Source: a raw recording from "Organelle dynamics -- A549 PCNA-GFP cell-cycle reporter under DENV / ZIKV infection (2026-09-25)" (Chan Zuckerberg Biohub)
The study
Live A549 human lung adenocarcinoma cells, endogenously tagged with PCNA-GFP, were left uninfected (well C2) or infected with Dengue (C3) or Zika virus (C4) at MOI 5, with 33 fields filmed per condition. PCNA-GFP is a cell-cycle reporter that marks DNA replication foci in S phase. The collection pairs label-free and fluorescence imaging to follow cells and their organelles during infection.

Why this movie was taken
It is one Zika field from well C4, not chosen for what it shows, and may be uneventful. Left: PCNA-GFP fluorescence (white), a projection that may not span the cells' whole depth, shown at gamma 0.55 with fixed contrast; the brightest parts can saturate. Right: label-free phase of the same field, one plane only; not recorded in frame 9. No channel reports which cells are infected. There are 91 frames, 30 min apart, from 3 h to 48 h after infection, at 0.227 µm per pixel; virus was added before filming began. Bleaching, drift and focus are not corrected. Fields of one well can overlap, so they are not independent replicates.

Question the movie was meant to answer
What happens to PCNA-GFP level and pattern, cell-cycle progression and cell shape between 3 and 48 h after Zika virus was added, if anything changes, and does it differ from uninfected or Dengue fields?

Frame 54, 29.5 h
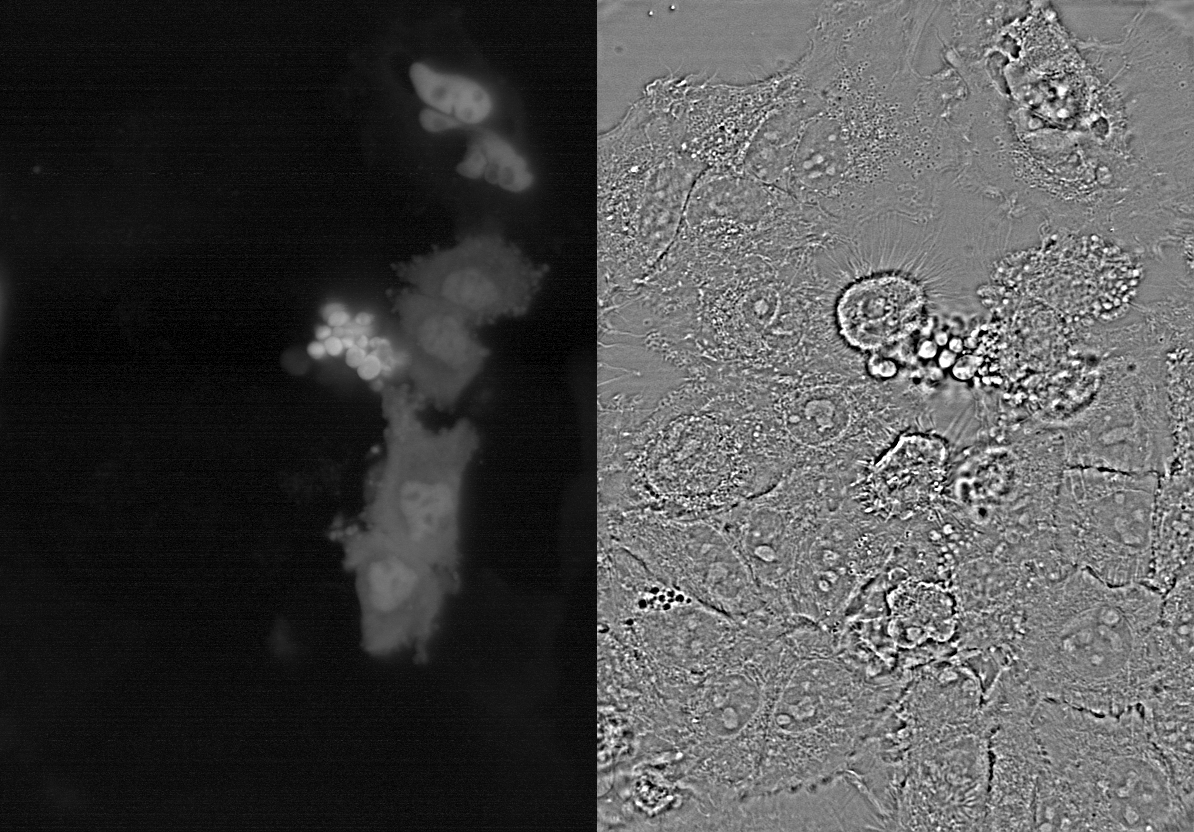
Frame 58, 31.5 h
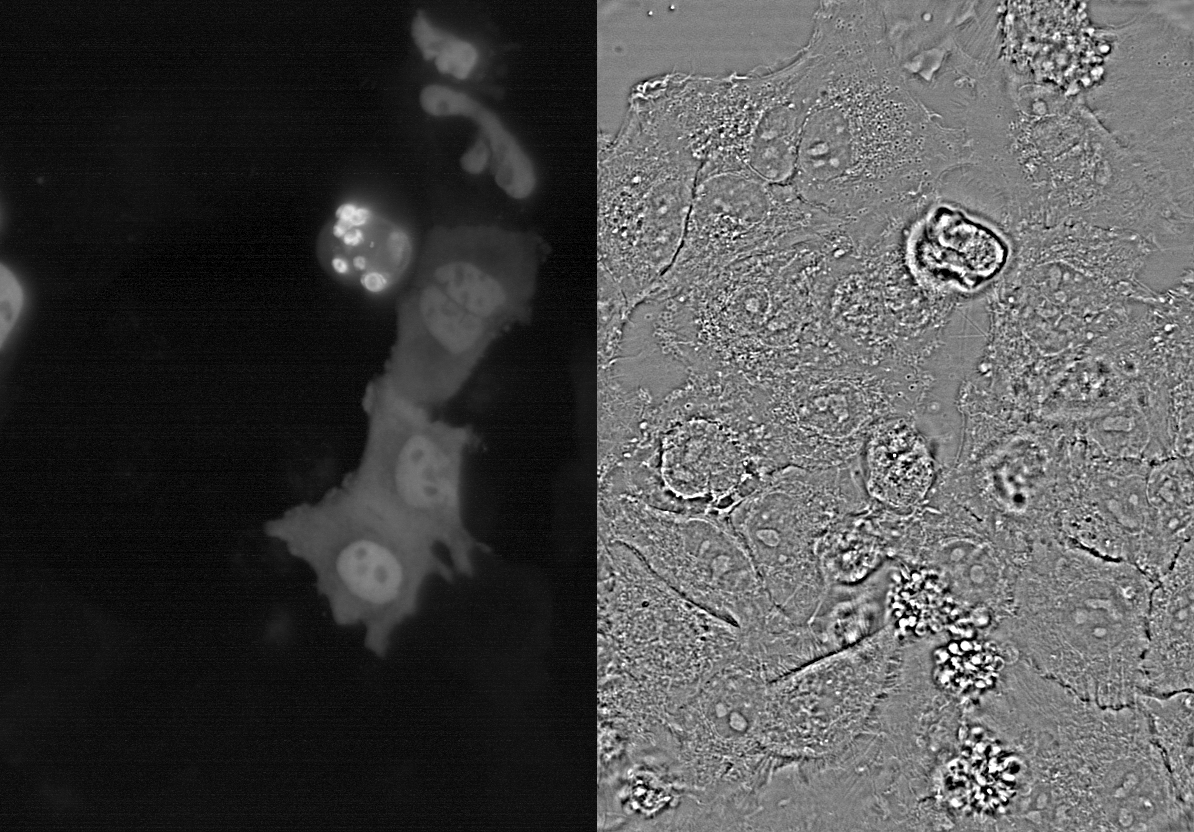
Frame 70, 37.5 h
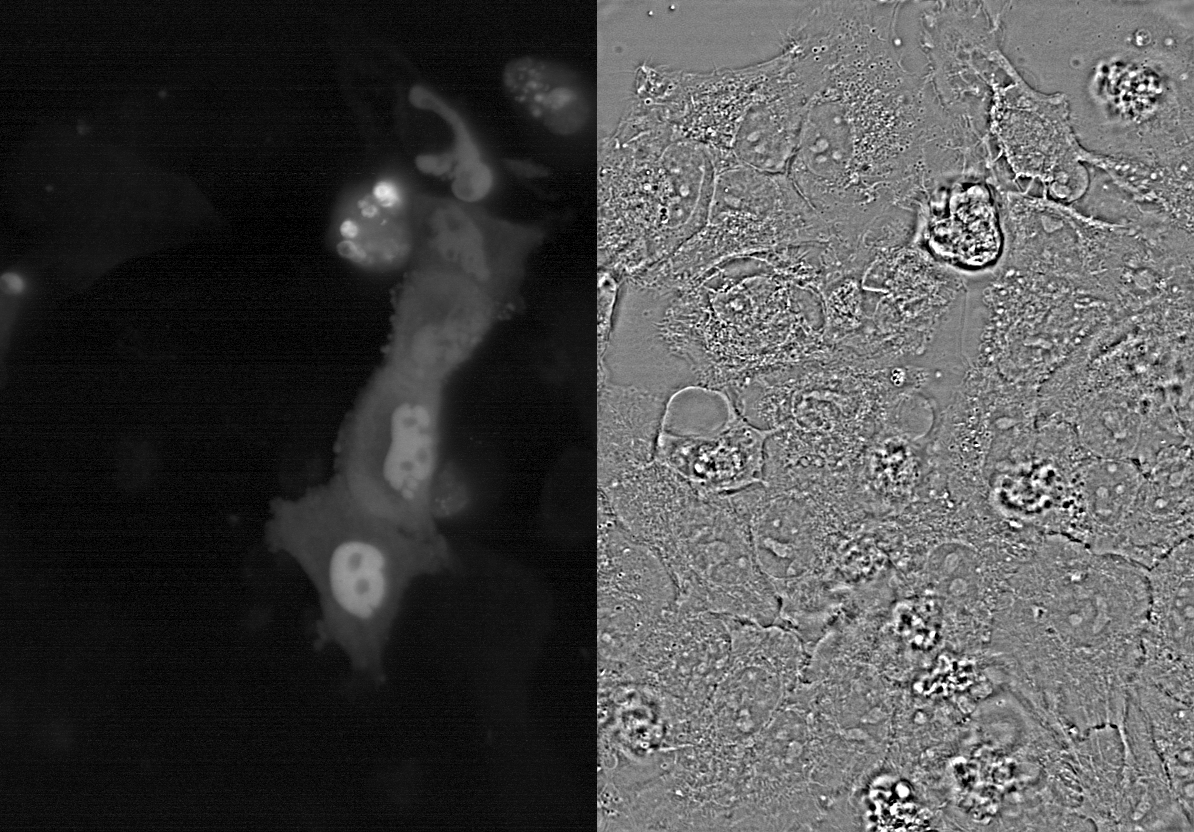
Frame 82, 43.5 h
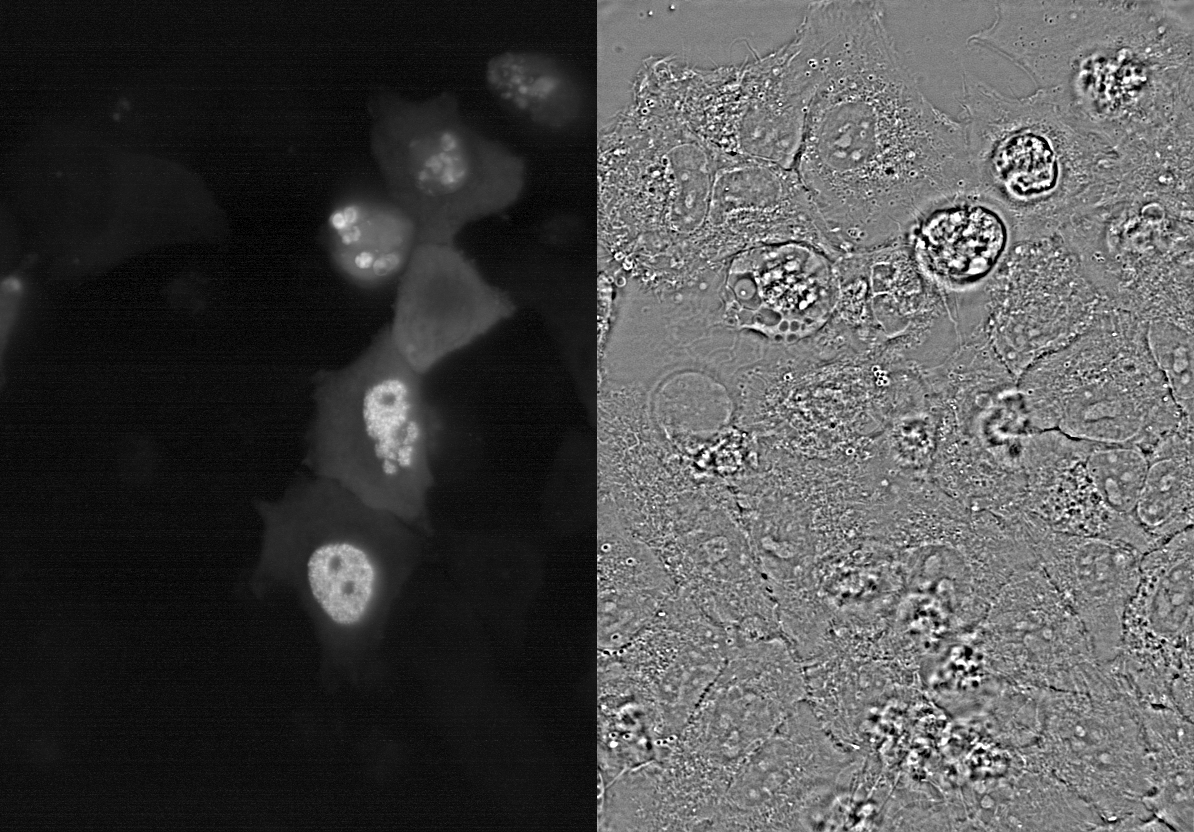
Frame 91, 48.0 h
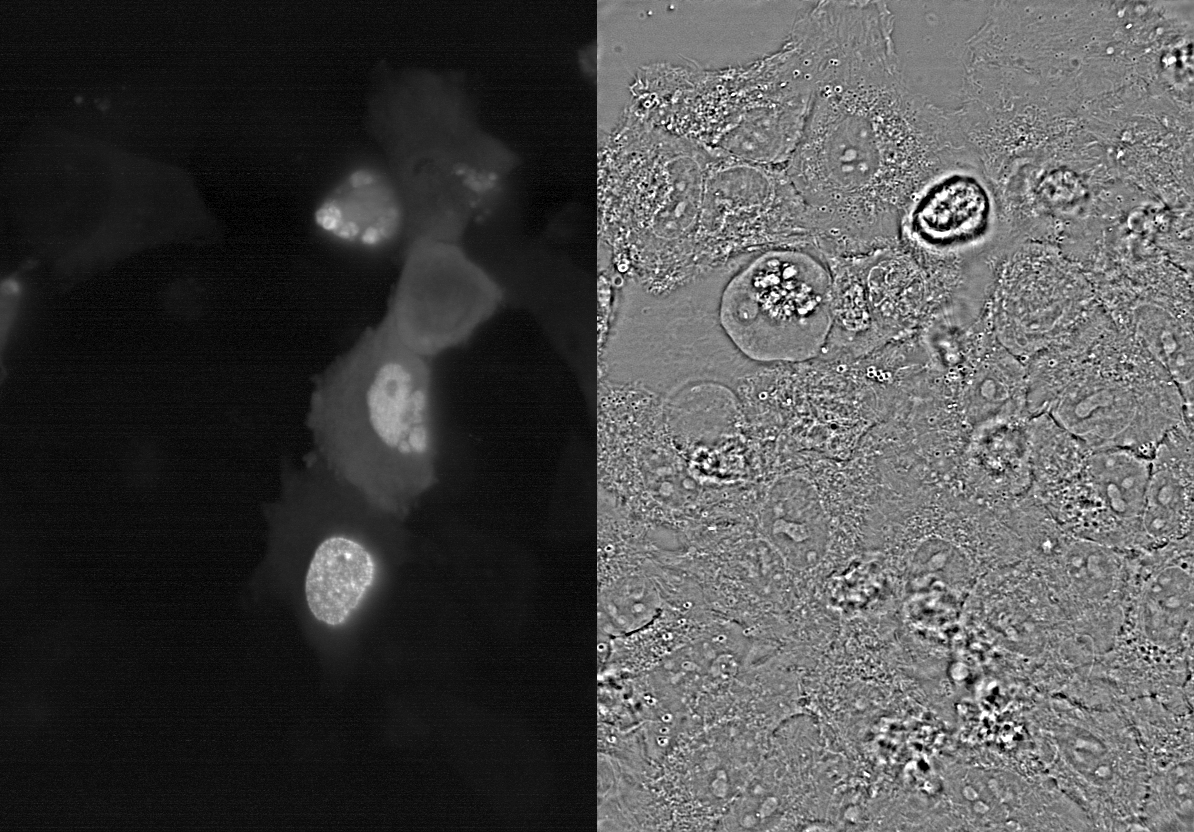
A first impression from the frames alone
One daughter fails to concentrate PCNA for about 14 h, and its central region later looks dimmer than its surroundings. Nuclear contrast fades by 33.5 h and never returns. From about 41.5 to 46.5 h the cell centre appears slightly darker than the surrounding cytoplasm, with curved bands around it. A simple rupture should equalise PCNA rather than invert the contrast. Possibilities are a lasting import failure with PCNA excluded by chromatin, or a perinuclear membrane compartment that excludes soluble protein. In other work, Zika gathers remodelled ER next to the nucleus. Phase shows perinuclear ridges here at the end. Projection and cell thickness could also produce a dim centre.

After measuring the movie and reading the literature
A dim pocket beside, not inside, the nucleus
In one cell in each of three Zika-treated fields, a zone dimmer in a soluble protein lies beside a still visible nucleus; it could be the membrane-packed virus compartment known from other studies, but nothing in these movies marks virus or membrane.

Three tests this reading needs were not possible: viral or ER staining, the z-stack, and a valid count in controls. Both automated control comparisons failed. What follows is therefore about three cells, one in each of three Zika-treated fields from one well.

A cell born near 29 h was reported to lose nuclear PCNA for about 14 h and to end with a centre dimmer than its cytoplasm. The dim centre is there. From 35.5 h to the end it is darker than all eight surrounding sectors. Its early deficit is modest, 12-25% against cytoplasm, deepening to 26-39% later. Its basin reaches about 10 µm across, then shrinks somewhat in the last frame.

The nuclear history as told is wrong. Nucleus/cytoplasm is 1.09 at 33.5 h but recovers to 2.04-2.11 at 36.5-38.5 h. The nucleus becomes hard to recognise only after about 39 h.

Those recovered frames answer the main question. A lobed, PCNA-rich nucleus and a separate dim zone are visible together. The zone then tracks continuously into the later dim centre. A nucleus that has begun to exclude PCNA is thus unlikely, though no nuclear marker confirms this after frame 74.

Field 0328 has a rounded dim zone beside a bright nucleus, although hand spots there gave zone/cytoplasm above 1 (1.14, 1.29). In field 0355 dim cytoplasm develops around an indented nucleus. In one half-hour step the nucleus falls from 140 to 74 while cytoplasm rises from 46 to 80; the zone rises from 32 to 52 but stays at 0.64 of cytoplasm. By eye the nucleus later refills beside a persisting zone; later hand spots do not confirm this. Leak and repair is an inference from this one event. The 0328 cell kept its nuclear signal, so the zone alone does not predict nuclear loss.

Published work offers the likely identity. Zika gathers ER into one large compartment beside a bean-shaped nucleus (PMC8699624), and live ER imaging shows clusters converging there (PMC10754076). Reduced nuclear-pore proteins are also reported (PMC7354628). What would be new is only seeing the compartment as a shadow in a soluble protein.

The projection may not span the cell, so a thinner or partly sampled centre could produce part of the dimness. No matching lasting zone was clear by eye in uninfected or Dengue fields, but one uninfected cell showed a round dimmer area in a single frame, and few Dengue cells were bright enough to judge.

Verdict: dim zone confirmed, fourteen-hour failure not confirmed, nuclear exclusion unlikely, perinuclear compartment favoured but unproven. The record has no paper.

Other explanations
1. Ordinary Golgi, centrosome or lysosome region, about 0.2. For: normal organelles also exclude soluble protein, and controls were not validly counted. Against: about 10 µm across in the main cell, and no clear lasting equivalent seen by eye in uninfected cells.

2. Thin cell centre, projection or depth effect, about 0.18. For: the projection may not span the cell; the 0328 spots were not darker than the outer cytoplasm. Against: bounded zone with inner and outer edges in 0355, and a zone that keeps its place while the main cell changes shape. Not excluded.

3. Nucleus that excludes PCNA (first reader's first option), about 0.12. For: round, central, and the old nucleus is not clearly seen after frame 74, so it could have moved into the zone. Against: zone and nucleus are separate in frames 66-72 and the track is continuous.

4. For the loss of nuclear PCNA: envelope leak and repair fits the one abrupt 0355 event; import failure alone should be slower (inference). In the main cell leak, pore damage and focus cannot be separated. The zone-bearing cell in 0328 kept a bright nucleus in the frames viewed, so a zone does not by itself mean nuclear loss.

5. Bleaching, saturation or repeated frames: rejected for the main zone; the comparison is within frame, levels are well below saturation, and frames are distinct.

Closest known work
NEAREST: PMC8699624 (opened in passages). Zika gathers ER into one large compartment beside a bean-shaped nucleus, mature in 79% of infected SNB19 cells by 24 h, mostly toroidal, sometimes spherical. Same: position, nuclear indentation, rough form. Differs: ER and viral stains, not a soluble protein's shadow. Left as new, if the identity holds: seeing it unstained in living A549 cells as a shadow in PCNA-GFP, and one leak-and-refill event beside it.

PMC13517270 (passages): NS3 alone builds a similar compartment. Differs: no soluble-reporter exclusion in what I read.

PMC10754076 (passages): live imaging of Zika ER clusters growing, merging and converging near the nucleus. Differs: ER marker, HeLa.

PMC7708840 (passages): crescent of dense tubular ER with dsRNA. Differs: fixed U87 cells.

PMC7354628 (passages): Zika and Dengue NS2B3 reduces nucleoporins; cites kidney-shaped nuclei; reports loss of nuclear-envelope integrity. Differs: no live leak and refill in what I read.

PMC5850402 (passages): live Zika NLS-GFP reporter; passages describe GFP entering nuclei.

PMC9640912 (not opened, abstract only): live ER reporter in Dengue.

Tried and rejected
- Closed-basin detector on six movies. It found the main and 0328 zones but hits do not separate conditions: second version 25, 9 and 23 in Zika, 45 and 20 in uninfected, 2 in Dengue. Viewed uninfected hits were nucleoli, gaps or junctions (12 shown, a sample). A lasting dark area in 0347 (about y700,x400, frames 63-88) was read as a gap between cells, not proven. The two Dengue hits were not viewed. The detector missed the 0355 zone; its hits there were at another nucleus. No valid count of absence.
- Automated juxtanuclear/peripheral ratio: medians 0.47, 0.57, 0.46 Zika; 0.62, 0.55 uninfected; 0.45 Dengue. No separation; minima fall on edges and junctions.
- Hand spots in 0355 after frame 39 and in 0328: values against the reading are given under best_explanation; spot placement was not verified frame by frame.
- A second basin in a neighbouring main-movie cell (about y445-457,x369-386, frames 64-79, depth 0.14-0.25) was not examined.
- Main-cell track before frame 66: discarded.
- Phase outline of nucleus or compartment: could not be drawn.

